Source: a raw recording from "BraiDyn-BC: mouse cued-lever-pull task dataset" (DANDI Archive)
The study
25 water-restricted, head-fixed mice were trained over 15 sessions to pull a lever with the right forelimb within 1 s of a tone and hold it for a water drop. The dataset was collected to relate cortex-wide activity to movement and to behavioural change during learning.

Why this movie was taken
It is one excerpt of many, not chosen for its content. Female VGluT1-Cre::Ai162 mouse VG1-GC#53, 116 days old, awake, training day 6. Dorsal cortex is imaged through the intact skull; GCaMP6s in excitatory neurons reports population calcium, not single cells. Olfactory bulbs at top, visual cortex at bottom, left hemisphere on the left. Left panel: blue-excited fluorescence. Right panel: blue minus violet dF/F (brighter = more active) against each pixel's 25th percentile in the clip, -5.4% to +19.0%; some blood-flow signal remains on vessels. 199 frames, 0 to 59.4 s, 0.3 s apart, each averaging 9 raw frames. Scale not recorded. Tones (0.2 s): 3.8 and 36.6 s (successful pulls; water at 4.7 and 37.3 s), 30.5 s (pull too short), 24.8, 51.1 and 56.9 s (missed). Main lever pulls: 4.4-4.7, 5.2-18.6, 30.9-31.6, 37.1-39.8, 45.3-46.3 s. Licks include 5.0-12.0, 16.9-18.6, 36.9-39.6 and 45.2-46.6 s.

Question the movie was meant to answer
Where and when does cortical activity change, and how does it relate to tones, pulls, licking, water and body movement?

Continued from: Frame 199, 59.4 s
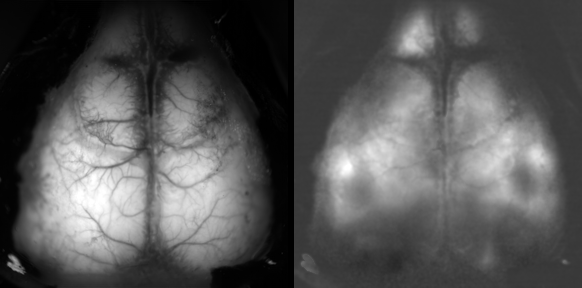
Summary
VGluT1-positive excitatory neurons alternate between broad sensorimotor activity and quieter states in which probable visual and barrel cortex often stand out. Spiking raises calcium, so GCaMP6s reports pooled activity that outlasts brief events. Activity rises cortex-wide after the first tone (4.2 s), around the first lick contact, then resolves into limb, frontal and probable mouth or face foci with pulling, water and licking. It stays raised on both sides while licking continues to 12.0 s, but has largely fallen by 13.2 s although the lever is still held, as body movement falls too, and visual cortex strengthens (14.4 to 15.6 s). A new surge accompanies licking near 17 s.

Broad responses also follow the missed tones (25.5, 51.9, 57.6 s), each of which the mouse answered by licking, the failed pull (31.2 s) and the rewarded pull (37.5 s), and accompany an untoned pull with licking (45.3 s). Limb areas often outlast frontal cortex, in two cases with brief later lever movements (19.4 to 19.7, 41.2 s), probably through repositioning and sensory feedback. Deep troughs near 3.0, 50.1 and 55.8 s precede one successful and two missed tones; the movie ends in another surge, with licking and body movement.

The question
The movie answers much of it. Excitatory activity changes in frontal, limb and lateral sensorimotor cortex of both hemispheres around every bout of licking, with or without a pull. Over 2 s periods, limb and frontal activity follows recorded body movement closely (correlation about 0.8), more than licking or lever position; visual cortex does not follow it (about 0). Quiet frontal cortex during holding (15.6 s) argues against holding alone as the driver. The untoned pull (45.3 to 46.8 s) shows that neither tone nor water is necessary, and the missed tones show that a main pull is not necessary. They do not show a response to sound alone, because licking began 0.3 to 0.5 s after each; in another session of this mouse, one missed tone without licking (18.4 s) brought only a small, brief limb rise and no mouth-area surge. Water cannot be separated from licking and pulling at 4.7 or 37.3 s. Limb dominance varies between sides, and residual blood flow limits interpretation. One clip cannot show learning.

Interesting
Retrosplenial cortex rises before several surges: at 3.3 s before the first tone, 16.5 s before licking, and 50.7 and 56.4 s before missed tones. It does not lead clearly at 24.8, 30.5 or 36.6 s. It could mark arousal or preparation from a quiet state. Confidence is moderate in the timing and low in the meaning, given the nearby sinus. Aligning many sessions to pupil and movement onsets, with violet-channel controls, would test it; silencing could test necessity.

Visual cortex often strengthens as sensorimotor drive wanes (14.4, 35.4, 43.8 s) and bursts at 48.9 s during stillness. This could reflect release from suppression, visual input or a waiting state. In voltage imaging, arousal depolarises then hyperpolarises primary visual cortex, and only hyperpolarises barrel cortex (PMC5883328). Confidence is moderate, since the lag varies and missed-tone responses can include visual cortex. Recording in darkness with body video would separate these.

The olfactory bulbs follow their own timing, staying active after licking (21.6 s), rising during stillness (29.7 s) and peaking after cortical foci (53.1 s). They still track body movement (correlation about 0.67), including that of the preceding 2 s, unlike frontal cortex. Sniffing or odour could drive mitral and tufted cells; faster sniffing does change their firing in awake mice (PMC6306510). Confidence is fairly high in the lag, low in its cause. Respiration recording and odour control would test it.

